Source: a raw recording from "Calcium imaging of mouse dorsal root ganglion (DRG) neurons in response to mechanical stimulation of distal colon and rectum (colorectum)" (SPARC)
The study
The authors remove mouse colorectum with its spinal nerves and T12 to S1 DRGs, still connected, into warm Krebs solution, and image whole ganglia while the colorectum is distended, sheared by fluid flow or exposed to chemicals. The aim is to characterise the chemosensitivity of colorectal afferents and where they lie.

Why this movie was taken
It is one of many recordings across ganglia, stimuli and apparently focal layers ("Lyr2"; meaning unconfirmed). L2 ganglion, male mouse, 26.4 weeks, zymosan group (not explained). VGLUT2 sensory neurons express GCaMP6f (brighter when calcium rises); widefield. Stimulus, from the file name: mucosal shear (20-30 ml/min in the record); onset times not recorded. Top: fluorescence, reduced in size. Bottom: same field, aligned, each spot's rise over baseline relative to its surroundings (black none, white 4%), lightly smoothed; it hides field-wide changes, and focus shifts, movement or debris can light it up. Rings or crescents during shifts are probably dust. 175 frames, 0 to 34.8 s, one in 12 kept, so brief events can be missed; the record's frame rate does not fit this file. Scale unknown. Few neurons in a ganglion serve the colon; the recording may be uneventful.

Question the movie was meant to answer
Do any neurons in this ganglion change calcium during the recording, and if so which, when and for how long?

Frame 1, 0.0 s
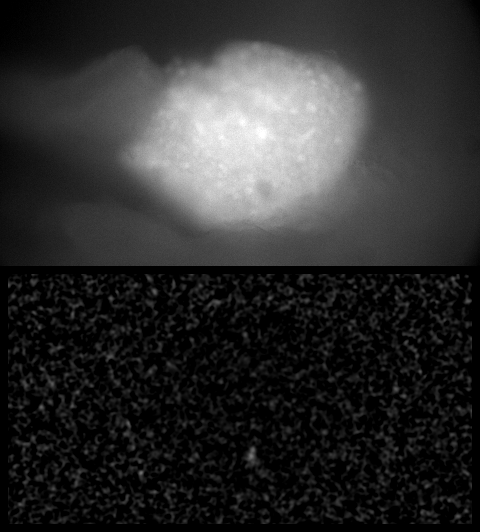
This is an L2 dorsal root ganglion, a cluster of sensory cell bodies wrapped by satellite glia. Each neuron sends one branch to the periphery, in some cases the colorectum, and another toward the spinal cord. When shear excites an ending in the mucosa, spikes travel up the axon and may invade the soma, where voltage-gated calcium channels open and GCaMP6f brightens. In other preparations this rise is fast, while the fall takes up to seconds as calcium is pumped out or stored. The experiment asks which somata respond to flow over the mucosa; because few L2 neurons supply the colon, most should stay quiet.

At the start the ganglion looks largely at rest. Its VGLUT2 neurons glow diffusely, with brighter somata scattered through out-of-focus haze, and a dim nerve or root leaves one end. Brightness alone does not mean activity, since indicator level, resting calcium and depth all contribute. Relative to baseline, one small patch is faintly raised, about a soma across, beside a dark spot in the ganglion. It could be a neuron with slightly elevated calcium, perhaps spontaneously active, but a small shift of that dark spot would look similar. Later frames must decide, and whether shear has begun is unknown.

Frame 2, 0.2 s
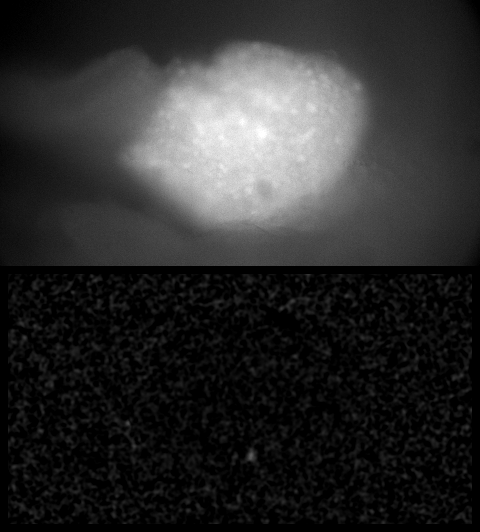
The ganglion stays quiet over this fifth of a second: no additional soma rises clearly above its baseline, so there is no sign yet of a new response to shear.

The small patch beside the dark spot persists in the same place, slightly more compact but not clearly stronger or weaker. Because it outlasts one frame while the surrounding speckle reshuffles and dims, random camera noise is an unlikely explanation. A neuron holding slightly raised calcium would behave this way, since somatic calcium and GCaMP6f both take longer than 0.2 s to recover after spiking. A small lasting displacement or focus change at the edge of the dark spot would persist too, and the spot's outline looks a little crisper now, so the patch remains only a candidate neuron. A fall toward baseline, or a later repeat without movement of the dark spot, would favour calcium.

A fainter point at the nerve-side tip of the ganglion is barely above the flicker and lies on a steep tissue edge, so I would not count it as activity.

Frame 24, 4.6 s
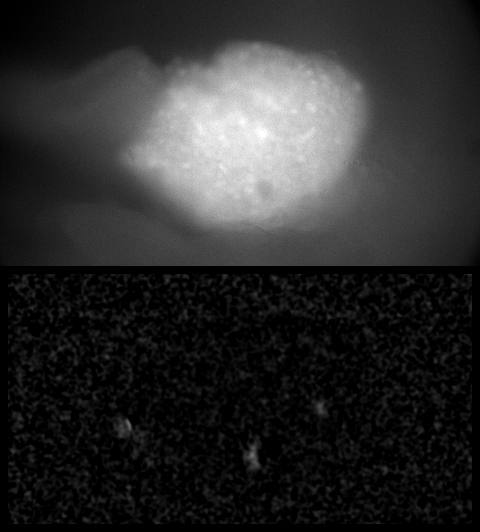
A region in the half of the ganglion away from the nerve may hold a weak calcium rise. It lifts from baseline after 3.0 s, levels off by 3.8 s and is still raised at 4.6 s, away from the dark spot and the ganglion edge. A neuron whose soma is invaded by a few spikes could do this, but the signal is only about 1% and spreads diffusely, so the source is probably out of focus beneath the imaged layer, or more than one cell. The somata around it stay put, so tissue movement is a poor explanation. With shear onset unknown, it cannot be called a shear response.

The two older signals look less neuronal. The patch beside the dark spot has lengthened along that spot's margin and stays raised, while the spot's own area shows no rise; I now favour displacement over calcium. The nerve-side tip has risen above flicker, brightening by 1.6 s, weakening by 2.4 s and returning by 3.8 s. Repeated spiking could do this, but its sharp crescent beside a small dark mark suggests debris moving. Most somata remain quiet.

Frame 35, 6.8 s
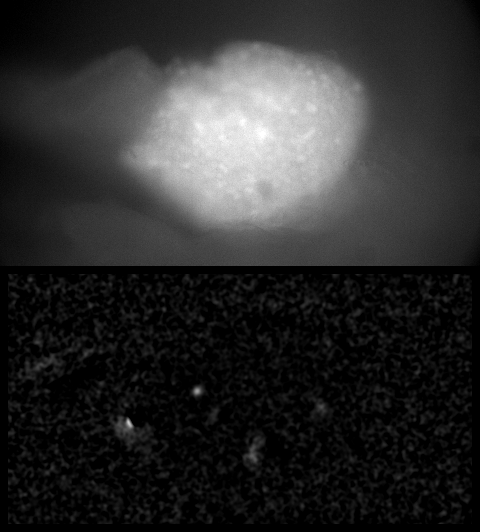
A neuron in the nerve-side half of the ganglion now gives the first convincing calcium transient. Its compact, round, soma-sized signal appears at 5.0 s, climbs to a peak near 6.2 s, begins to fall by 6.6 s and is a little over half its peak at 6.8 s. It grows in one place, away from the ganglion edge and dark spot, while the surrounding somata do not move, so motion is a poor explanation. A climb lasting over a second suits a train of spikes, each adding calcium before the last is cleared, more than a single spike. The rise is about 5%, probably diluted by out-of-focus haze. Shear could be driving it, but so could spontaneous firing.

The drop by 6.8 s is already smooth, as calcium clearance would be. The nerve-side tip flares again and a band along the nerve edge lights up at the same time, but the ganglion around this neuron stays still, so these need not affect its decay. The faint candidate in the opposite half holds a weak plateau without developing into a clear transient.

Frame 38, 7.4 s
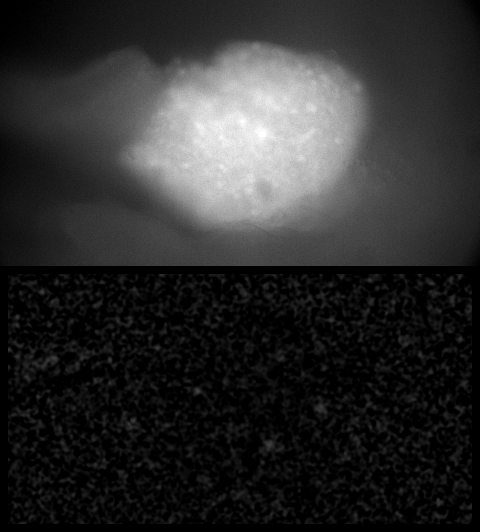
The neuron in the nerve-side half is clearing its calcium now that its firing has probably slowed or stopped. Its signal stays round and in place and roughly halves every half second, through 7.0 and 7.2 s, to a quarter of its peak at 7.4 s, where it is still just above the flicker. With the rise from 5.0 s and the peak near 6.2 s, this is one transient of about 2.5 s, if the labelled times hold. Such a fall fits pumps and stores removing somatic calcium while GCaMP6f releases it.

The nerve-side tip collapses abruptly between 7.0 and 7.2 s, and the patch beside the dark spot crosses to another part of that spot's margin. Somata elsewhere in the ganglion hold their positions, so something local at these two sites moved, perhaps debris lying over the tissue, rather than the ganglion. The faint candidate in the opposite half persists unchanged, unresolved. If shear is still flowing, this neuron either adapted or was firing spontaneously; a repeat would help only if the stimulus timing were known.

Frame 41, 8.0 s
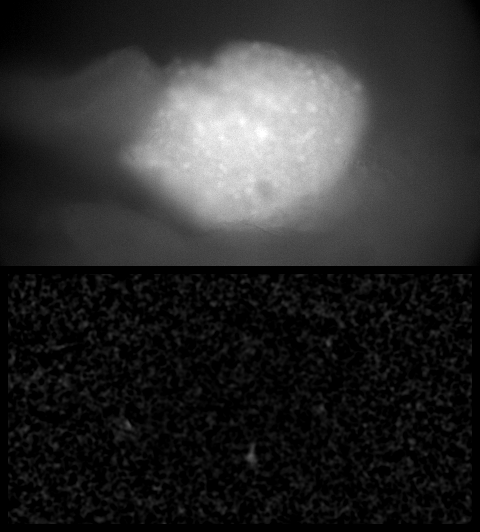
The responding neuron is back near its resting calcium: its soma fades into the flicker by 7.6 to 7.8 s and does not rise again by 8.0 s. That completes a single transient, with no sign here of renewed firing. Pumps and stores probably cleared the calcium, and if shear is still flowing it is not sustaining a response visible in this soma.

What brightens now is best explained by local displacement. The patch that had crossed the dark spot's margin fades by 7.8 s, and at 8.0 s a narrow streak is back where the patch lay at the start, as expected if the spot shifts to and fro over bright tissue; a neuron would not swap sides. The nerve-side tip also returns as a sharp crescent from 7.8 s. The ganglion as a whole neither shifts nor clearly loses focus.

The faint candidate in the half away from the nerve persists to 7.8 s and is slightly weaker at 8.0 s. Its slow, weak plateau could be raised calcium in an out-of-focus neuron, so it remains unresolved.

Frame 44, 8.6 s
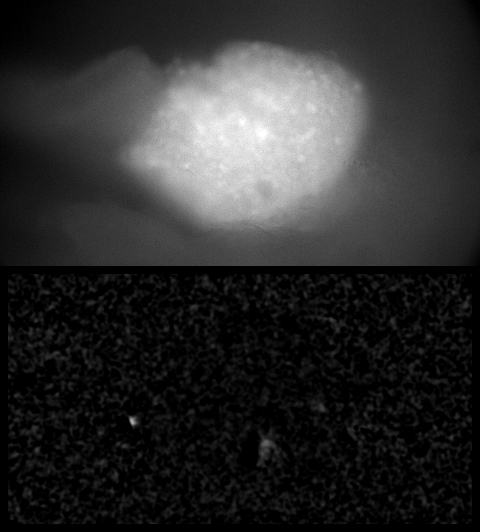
The ganglion is mostly quiet here: no soma produces a convincing new calcium transient, and the neuron that responded earlier shows no second rise.

Two sites far apart change together between 8.2 and 8.4 s and hold to 8.6 s. The nerve-side tip sharpens into a bright point with a dark edge, and the dark spot gains a bright patch with a signal-free gap alongside, where the narrow streak had been. Calcium entry would brighten a soma without emptying its neighbour, so these paired gains and losses fit displacement. The somata around and between them keep their positions, so the ganglion is not tilting or being pulled as a whole; the dark spot and the tip's dark mark move over still tissue. Loose material stirred by perfusion could do this, but that is a guess.

The faint candidate in the half away from the nerve dips at 8.2 s and is present again at 8.6 s. With no movement of the somata around it, weak raised calcium remains possible, but it is too diffuse to assign to one neuron.

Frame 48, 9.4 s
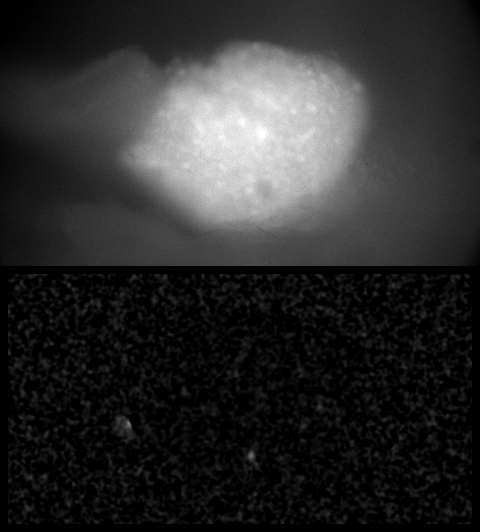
The ganglion shows no convincing new neuronal response, and the neuron that fired earlier stays at rest. Both unstable sites reverse together: the nerve-side tip fades by 9.0 s while the patch beside the dark spot dims, nearly vanishing by 9.2 s. By 9.4 s the tip signal has returned as a broader patch where its dark edge had been, and a narrow streak sits on the opposite margin of the spot, as at 8.0 s. The tip patch is roughly soma-sized, so calcium entry is possible, but its sharp inner edge and its timing with the spot favour displacement. The somata between these sites stay still, so whatever moves is local to them and may lie over the tissue.

The faint candidate in the half away from the nerve is clear at 9.0 s, when both motion signals are weak, and slightly dimmer at 9.4 s. It has been raised for about 6 s, through positions of the dark spot on both sides. That modestly supports raised calcium in an out-of-focus neuron, though at about 1% it is not established.

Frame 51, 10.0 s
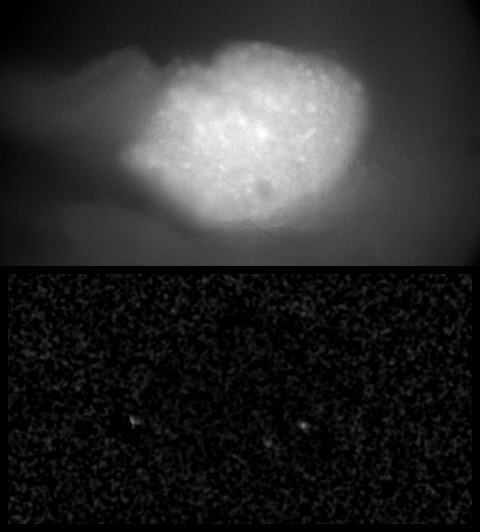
A second neuron starts a calcium rise, on the dark spot's side of the half away from the nerve. A compact signal over a small, bright soma is barely visible by 9.4 s, clearer at 9.8 s and strongest at 10.0 s, about 2% above rest, without changing place. Spikes arriving faster than calcium is cleared could produce this climb. It is distinct from the earlier faint candidate, which lies a little farther toward the edge and is much more diffuse.

The nerve-side tip patch holds to 9.6 s, vanishes by 9.8 s and returns smaller and farther inward at 10.0 s, while the streak beside the dark spot fades and a weak patch appears on its opposite margin. The second neuron began brightening before that reversal, and the somata around it do not move, so calcium is a better reading than motion. The neuron that fired earlier remains quiet.

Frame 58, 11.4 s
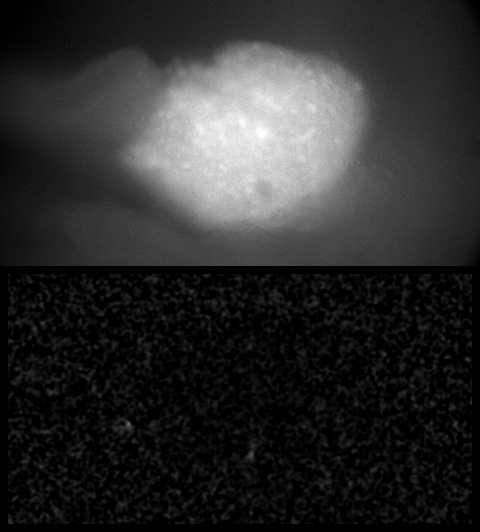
The second neuron, on the dark spot's side of the half away from the nerve, completes a brief calcium transient. Its signal stays compact and in place, still bright at 10.2 s, half its peak by 10.8 s and close to the flicker by 11.2 s. With the rise from about 9.4 s, it lasted nearly 2 s, somewhat shorter than the first neuron's and less than half its size, which would suit fewer spikes followed by calcium clearance.

The nerve-side tip fades alongside this soma, but the patch beside the dark spot stays bright until 10.4 s while the soma is already falling, and earlier shifts of the spot did not light it. Its neighbours also stay still, so this is probably calcium.

The two unstable sites then change again: the tip returns from 11.0 s, and by 11.4 s the streak is back on the dark spot's opposite margin, as at 8.0 and 9.4 s, without the second neuron returning. The first neuron remains quiet, and the older faint candidate is no clearer than flicker. Neither transient can be tied to shear.

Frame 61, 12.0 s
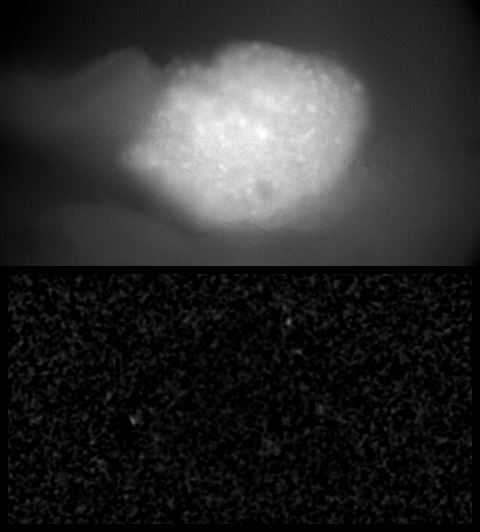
A third neuron begins to gain calcium, close to the ganglion margin in the half away from the nerve, on the side opposite the dark spot. Its compact point emerges by 11.6 s, is clearer at 11.8 s and still climbing at 12.0 s, nearly 2% above rest. Spikes reaching the soma faster than calcium is cleared would do this. It lies far across the ganglion from the second neuron, so it is a different cell. Fainter points appear in the same half, one of them a little deeper than the margin neuron, barely above flicker.

The dark spot shifts again at the same time: its streak strengthens at 11.6 s, weakens at 11.8 s and is gone by 12.0 s, when a faint patch lies on the opposite margin, and the nerve-side tip signal vanishes at 11.8 s and returns farther inward as a sharp wedge. This repeats the sequence of 9.6 to 10.0 s, so the displacement recurs, but the ganglion itself stays in place and in focus. The margin neuron starts before the reversal, which favours calcium. The first neuron shows no convincing repeat.

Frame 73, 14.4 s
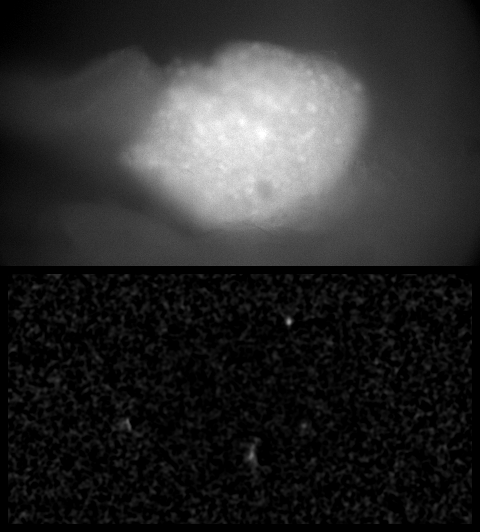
The margin neuron fires two weak bursts in the half away from the nerve. Its calcium peaks near 12.4 s at about 2.5%, while the nerve-side tip signal is nearly absent, falls by more than half by 13.2 to 13.4 s without quite reaching rest, then climbs from 14.0 to 14.4 s in the same place, slightly higher than before. A soma that partly clears its calcium between bursts would behave this way.

The second climb coincides with a shift of the dark spot: the patch beside it fades by 14.0 s and a streak appears on the opposite margin at 14.4 s, as the tip signal returns farther outward. However, the margin neuron has now brightened with the spot in both positions, and the tissue does not move with the spot, so calcium is the better reading.

The faint signal returning on the dark spot's side of that half lies over the second neuron, which probably fires again, weakly, from about 14.0 s. The first neuron stays quiet. Without stimulus timing, none of this can be linked to shear.

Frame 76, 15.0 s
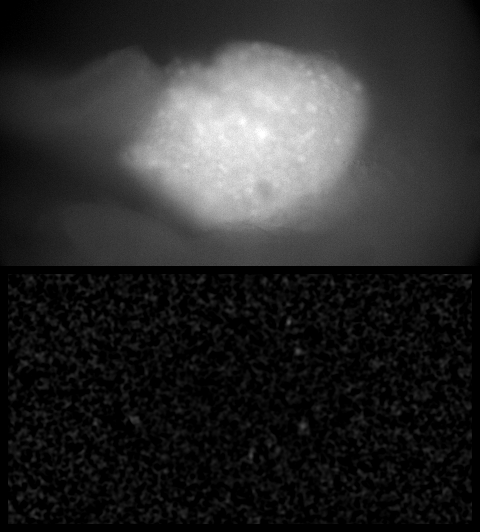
The margin neuron's second weak burst is ending. Its signal is lower at 14.6 s, falls further by 14.8 s and is at about half its peak at 15.0 s, always in the same place, as calcium clearance after a short burst would produce. The streak beside the dark spot fades between 14.6 and 14.8 s and the nerve-side tip signal vanishes at 14.6 s and reappears farther inward, but the somata around the margin neuron do not move, so this need not affect its decay.

The second neuron, on the dark spot's side of that half, holds raised calcium again: the same small soma that fired at 10 s is clearer at 14.6 s, peaks near 14.8 s at almost 2% and is a little dimmer at 15.0 s. A weak burst would do this, and its repeat at one fixed place strengthens the earlier transient.

A fainter point a little deeper than the margin neuron is also raised at 14.6 to 15.0 s, at about 1 to 1.5%. It may be a further neuron starting to fire weakly. The first neuron remains quiet.

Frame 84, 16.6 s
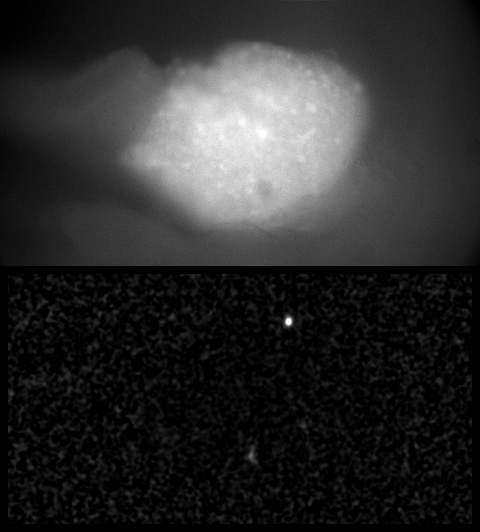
The margin neuron, in the half away from the nerve, now fires strongly, giving the clearest calcium signal so far. Its soma is only modestly raised at 15.2 s, jumps between 15.2 and 15.6 s and stays bright to 16.6 s, at 6% or more above rest, and it now stands out in the fluorescence itself. A fast climb followed by a hold of at least a second suits a high-frequency burst with continued spiking, voltage-gated calcium entry keeping pace with clearance.

Motion explains this poorly: the signal beside the dark spot strengthens only gradually, and the nerve-side tip flickers and is gone by 16.4 s while the soma holds. This makes its two earlier rises more likely to be weaker bursts. The second neuron, on the dark spot's side, stays weakly raised, a little brighter at 15.8 s and lower at 16.6 s, and the first neuron stays quiet. Shear could be driving the margin cell, but spontaneous firing remains possible.

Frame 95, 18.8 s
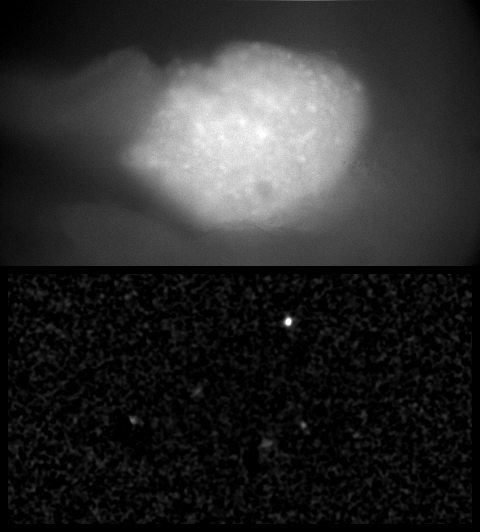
The margin neuron keeps its calcium high, so it is probably still spiking. It reaches its largest rise, nearly 8% above rest, around 17.4 s and is still above 6% at 18.8 s, much longer than its earlier rises and longer than clearance after one brief burst would usually allow. In a similar preparation, separate spikes could be followed to 4 Hz and merged by 8 Hz (PMC6513768), so a smooth plateau suits sustained firing, though the sparse frames here would blur slower trains too. It also holds while the patch beside the dark spot changes sides and the nerve-side tip returns with a dark area beside it. Tonic firing to continuing flow would look like this, but so would sustained spontaneous discharge.

The first neuron, in the nerve-side half, probably fires again: its soma brightens from 18.0 s, peaks near 18.4 s at about 2% and is already weaker at 18.8 s. This begins before the dark spot shifts, in the same place as its earlier transient, so a short burst fits. The second neuron, on the dark spot's side, remains weakly raised throughout and is slightly brighter by 18.8 s, consistent with sparse firing.

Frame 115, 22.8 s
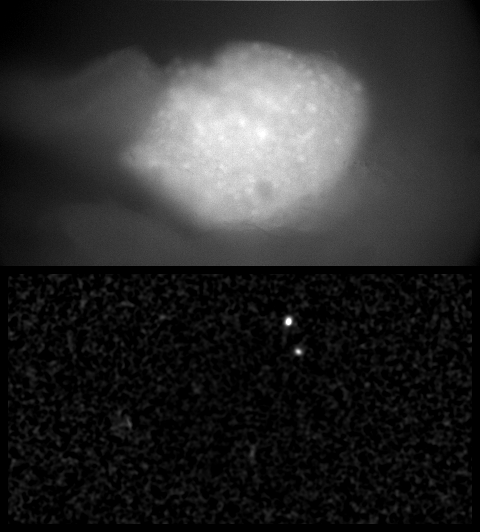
Four neurons are active in this interval. A neuron a little deeper than the margin cell joins it: its compact soma lifts from baseline at about 21.0 s, is strong by 22.0 s and holds at 22.8 s, about 3% above rest. It lies where the faint point was raised at 15.0 s. The hold continues as the patch beside the dark spot nearly vanishes, so calcium entry during a spike train is the best reading. Shared drive from flow could recruit both neurons, but their strong rises begin nearly 6 s apart.

The margin neuron stays about 6% above rest, now for over 7 s, consistent with continued spiking.

The first neuron, in the nerve-side half, gives two more transients: it is at rest by 19.6 s, rises to a peak near 20.6 s at almost 3%, fades, and rises again near 22.4 s more weakly. The second neuron, on the dark spot's side, reaches its strongest signal near 19.8 s, about 2%, and returns to baseline by 21.4 s after some 7 s of weak elevation. Both sit over fixed somata and change independently of the dark spot, so short bursts, with clearance between them, explain them better than motion.

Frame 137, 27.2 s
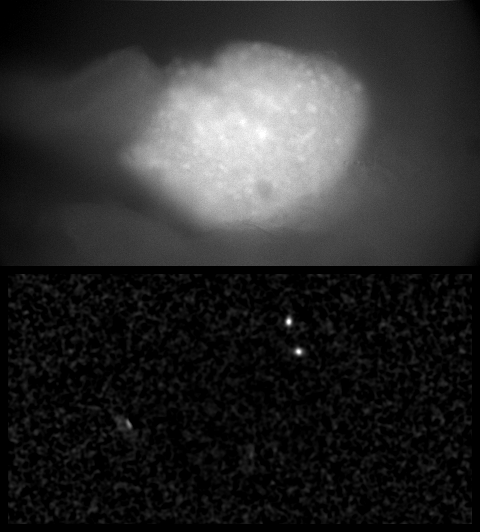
Two neurons in the half of the ganglion away from the nerve are now active together, with sustained calcium that suggests ongoing spiking in both. The deeper one climbs a little after 22.8 s and levels off from about 24.2 s at roughly 3.5% above rest, still there at 27.2 s, about 6 s after its rise began. Calcium entry is probably matching clearance. The margin neuron, raised for over 11 s, holds near 6% until 26.4 s, then falls to about 4% by 27.2 s, so its discharge is probably slowing while its neighbour's is not.

Both neurons hold while the nerve-side tip sharpens, vanishes by 25.8 s and returns at 27.2 s, so motion does not explain their activity. Staggered onsets would fit endings with different thresholds for flow, or independent spontaneous discharge.

The first neuron, in the nerve-side half, gives another weak transient, rising by 23.6 s, strongest near 23.8 s and gone by about 25.2 s. It follows those near 18.4, 20.6 and 22.4 s, so this cell is probably firing short bursts every 1.5 to 2 s, then falls silent.

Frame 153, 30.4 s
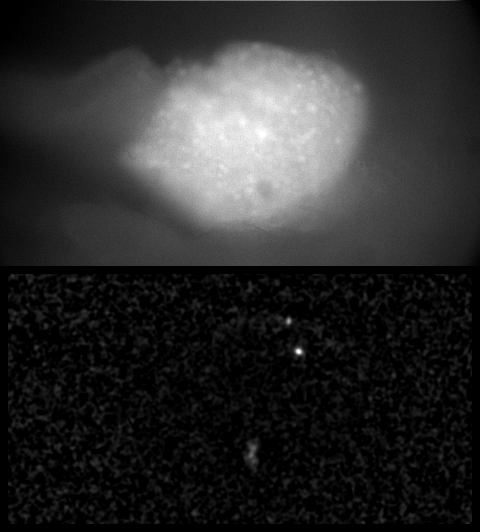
The two active neurons now part ways: the margin neuron is probably slowing its firing while the deeper one keeps spiking. The margin neuron's calcium declines steadily from about 4% above rest at 27.2 s, through 28.8 s, to under 2% by 29.8 s, after roughly 14 s raised. This fall takes over 2 s, several times slower than the first neuron's clearance after its burst at 6.2 s, so spikes probably became sparse gradually rather than stopping at once. Much of it happens while the nerve-side tip and dark-spot signals are nearly absent, so displacement is not its cause.

The partial return at 30.2 to 30.4 s is probably a small new burst. The tip vanishes and the streak beside the dark spot strengthens around the same time, but the tissue holding this neuron does not move with them.

The deeper neuron stays bright throughout, now about 9 s after its rise began, which argues against a general focus loss in that half. If both are responding to flow, one may be adapting sooner; independent spontaneous firing would also fit. The first neuron shows no convincing repeat.

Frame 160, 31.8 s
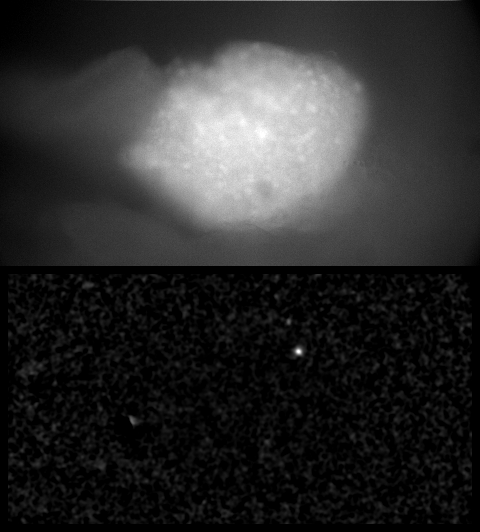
The margin neuron lets its calcium fall again after the brief return at 30.4 s, while the deeper neuron is probably still spiking. The margin soma stays moderately raised to 30.8 s, weakens by 31.2 s and is faint from 31.4 to 31.8 s. Pumps and stores clearing calcium after a short burst would produce this decay of about a second. Most of the fall comes while the signal beside the dark spot holds fairly steady; only at 31.8 s has that signal vanished and the nerve-side tip flared, too late to explain it. A small burst at 30.4 s is therefore the better reading.

The deeper neuron holds about 3.5% above rest through that shift of the dark spot, now over 10 s after its rise began, so continued calcium entry remains the best reading. Its persistence as the margin neuron quiets suggests that the two fire independently or adapt at different rates to flow. No other neuron shows a convincing rise.

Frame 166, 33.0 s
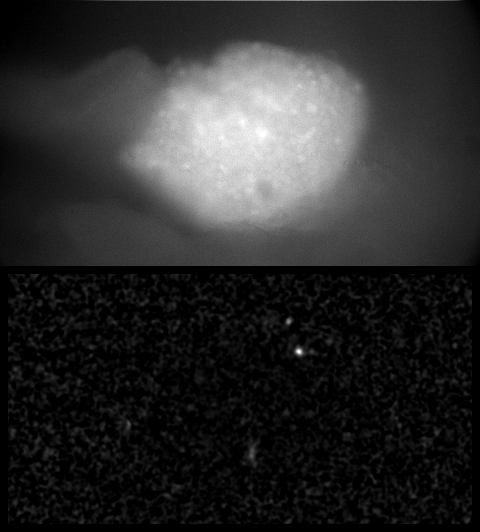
The deeper neuron is probably still spiking, while the margin neuron may be starting another weak burst. The deeper soma holds a steady 3 to 3.5% above rest to 33.0 s, 12 s after its rise began, with no sign of a slow decline. Holding calcium that high for so long probably needs continued entry against pumps and stores.

The margin soma never quite returns to baseline. It stays faint to 32.4 s, then becomes a little clearer from 32.6 s, far below its earlier plateau. A few spikes added to incompletely cleared calcium would do this. The gain begins while the nerve-side tip and dark-spot signals are nearly absent, which favours calcium. The dark spot's bright margin then changes sides and the tip returns by 32.8 s, but the tissue does not move with them.

The first neuron stays quiet, and no new soma joins in.

